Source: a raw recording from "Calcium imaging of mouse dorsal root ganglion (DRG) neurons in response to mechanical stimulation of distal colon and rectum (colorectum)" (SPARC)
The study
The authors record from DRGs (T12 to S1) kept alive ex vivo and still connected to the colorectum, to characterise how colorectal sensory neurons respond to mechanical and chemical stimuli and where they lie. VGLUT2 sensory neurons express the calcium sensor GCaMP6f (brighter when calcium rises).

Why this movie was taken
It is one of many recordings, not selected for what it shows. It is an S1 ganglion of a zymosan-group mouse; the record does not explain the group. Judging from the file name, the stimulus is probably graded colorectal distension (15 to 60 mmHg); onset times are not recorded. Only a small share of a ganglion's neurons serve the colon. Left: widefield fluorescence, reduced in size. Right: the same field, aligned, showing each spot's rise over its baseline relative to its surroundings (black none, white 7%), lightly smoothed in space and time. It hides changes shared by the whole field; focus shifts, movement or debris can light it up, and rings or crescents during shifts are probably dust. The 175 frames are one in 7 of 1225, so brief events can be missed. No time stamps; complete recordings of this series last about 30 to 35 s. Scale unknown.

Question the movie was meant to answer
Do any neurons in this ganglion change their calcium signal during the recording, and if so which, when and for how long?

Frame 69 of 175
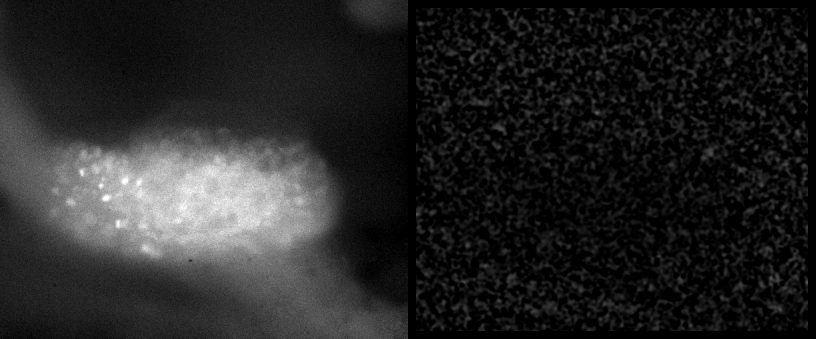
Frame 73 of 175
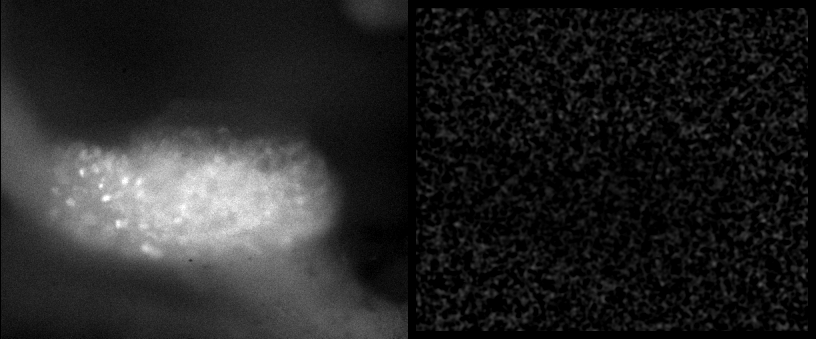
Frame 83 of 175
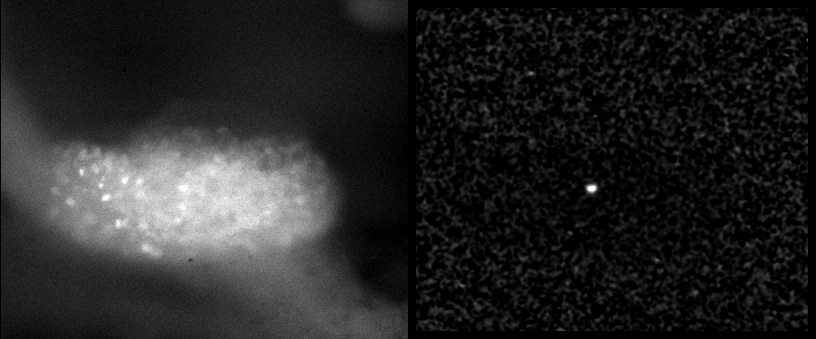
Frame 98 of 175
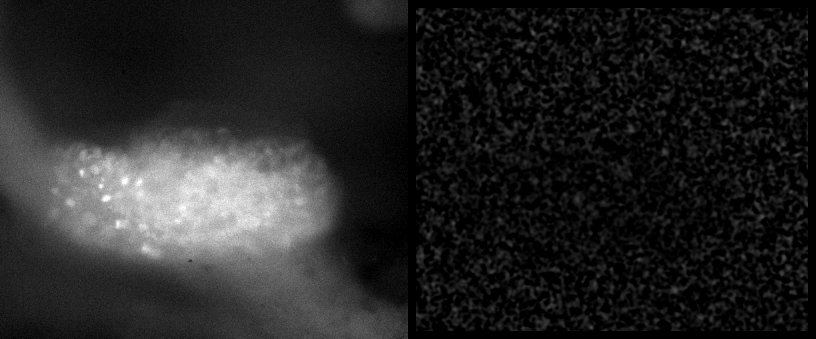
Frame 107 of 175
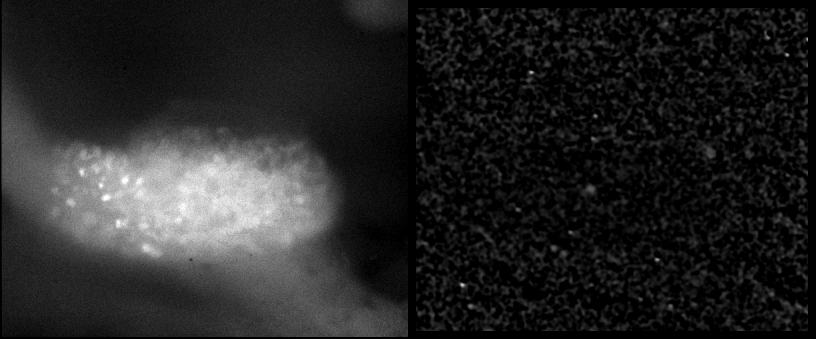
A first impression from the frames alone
One neuron builds a train-like calcium signal after the second tissue slip, then loses it while the slip still holds. Seen: a compact, single-cell spot is faint at 75, bright at 80, strongest around 83-86, well down by 90 and gone by about 95. The notes place the slip's onset near 73 and its return near 97. The climb over about 2 s outlasts the slip's movement, and neighbouring bright cells stay dark, so displacement alone does not explain it. Known: GCaMP6f signals add up when spikes repeat, and many stretch afferents adapt. Inference: if the slip reports distension, this is a slowly recruited, adapting colorectal afferent. No adjacent cell rises with it, which argues against spread to neighbours.

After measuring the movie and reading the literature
Gut-linked nerve cell answers one step, quits early
In a mouse sensory ganglion still attached to the gut, one nerve cell lit up as the third of four tissue pushes (probably gut-stretching steps) began and faded before that push ended, but in a separate recording the same cell burst during the fourth push instead and did not fade early.

What cannot be tested comes first. There is no pressure log, no contraction record and no unstimulated control, and nothing proves the cell serves the colon. A test of step drive also failed in the second recording: the cell is not more active inside displacement epochs than outside (p = 0.54).

What is seen is solid. One cell is at baseline at frame 72, climbs from 74, reaches about 11% at 83-86, halves by 90 and is back by 95-98. None of 383 control positions exceeded 2.2%.

Could processing have produced it? The trace comes from the raw left panel, not the filtered one. It is unchanged by alignment. The frames are single frames taken one in seven, not averages, so individual spikes are missed but a 20-frame rise and fall is not created. Clipping flattens the peak, yet never-clipped rim pixels show the same rise and fall. Reduced size and pre-alignment do not create a local change in one cell.

The deposited frames appear pre-aligned, so movement was read from their blank edges: epochs at 41-64, 73-97 and 106-129, nearly the same in both recordings. This fits the published four 5-s steps. The burst lies in the third epoch, not after a second slip, and begins within a frame of it. The signal falls while displacement holds. The observation is confirmed.

The interpretation is partly supported. The sister recording contains the same cell, again bursting from an epoch onset: 2 of 2 bursts. But it does so in epoch 4, at about 14%, outlasting the epoch with a second peak after release. Early fading thus occurs in 1 of 2 bursts. In this movie the largest displacement evokes only 3.5%. Further blips occur, 13 here and 10 there, mostly not at onsets. The fall is about as fast as the sensor recovers, so firing may simply have stopped. Gradual adaptation is not shown.

In other mice, 1 of 8 cells measured showed a rise and fade peaking in step 3. Of nine spots checked in this ganglion, only two were clearly active in both runs, and both changed favoured epoch; focal plane may explain the others.

A step-recruited but unreliable mechanosensitive afferent is the best account, at about 55%; contraction-driven or irregular firing remain open. Adaptation and run-down of colonic afferents are known, and the source laboratory reports distension trains. What is left is a single-cell caution about classifying neurons from one run. Repeated identical steps with pressure logged would settle it.

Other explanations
1. Excited by a contraction or local wall movement rather than steady pressure, about 22%. For: climb over about 2 s, responding step changes, Lyr1 second peak near 132 after release; the 2021 Krebs recipe lists no nifedipine, the 2019 one does. Against: both bursts start at displacement onset. Untested.
2. Irregular or spontaneous bursting coinciding with steps, about 15%. For: 13 and 10 blips outside the bursts, mostly not at onsets; Lyr1 p = 0.54; different step in each run. Against: 2 of 2 burst onsets at epoch onsets; quiet from about frame 118 in the main movie.
3. Ganglion tug or non-colonic cell, about 6%. For: the ganglion moves. Against: largest displacement gives almost nothing here.
4. Artefact, about 2%. Against: see artefact tests in the report. Pixel-sized specks at 107-130 and the field dip at 158 are non-neuronal but elsewhere in time and place.
A pressure leak inside the step would also explain the fade without adaptation; the edge shift does not fall before 97, which argues against a large leak but cannot exclude it.

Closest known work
NEAREST: PMC7991386 (opened): same laboratory, preparation, sensor and stimulus; distension evokes fused transients and cells are sorted by step. Left as new: one cell whose favoured step differs between two runs and which stops early in one of them; a single-cell case only.
PMC6513768 (opened, Methods, Results, part of Discussion): same approach, 791 afferents, 8.3% in S1, summation above 0.5 Hz. Differs: nifedipine and indomethacin present; no within-step kinetics in the parts read.
PMC4220011 (opened, passages): mouse colonic nerve activity peaks then adapts to a plateau during a 1-min 80 mmHg distension, and peaks shrink on repeats. Same: adaptation and run-down are known. Differs: splanchnic multi-unit, minutes-long.
PMC3791392 (opened, passages): maintained stretch gives maintained firing in rectal endings; contrasts with the early fade.
PMC13254814 (opened, passages; bladder): nothing found on this.

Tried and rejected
Phase-correlation drift of the left panel: only sub-pixel flicker since frames seem pre-aligned; replaced by blank-edge width. Dust tracking: too noisy. Lyr1 and Lyr2 as simultaneous planes: rejected, same-cell traces r = -0.15 and the 3% field dip at 158 is only in the main movie. First pass on four other movies split the panels wrongly, discarded and redone. Peak height as firing rate: rejected, clipping. Earlier wording that the fall outside clipping was already fitted was tightened by a refit on frames 89-97. Zymosan against saline: not attempted, one zymosan mouse with distension.

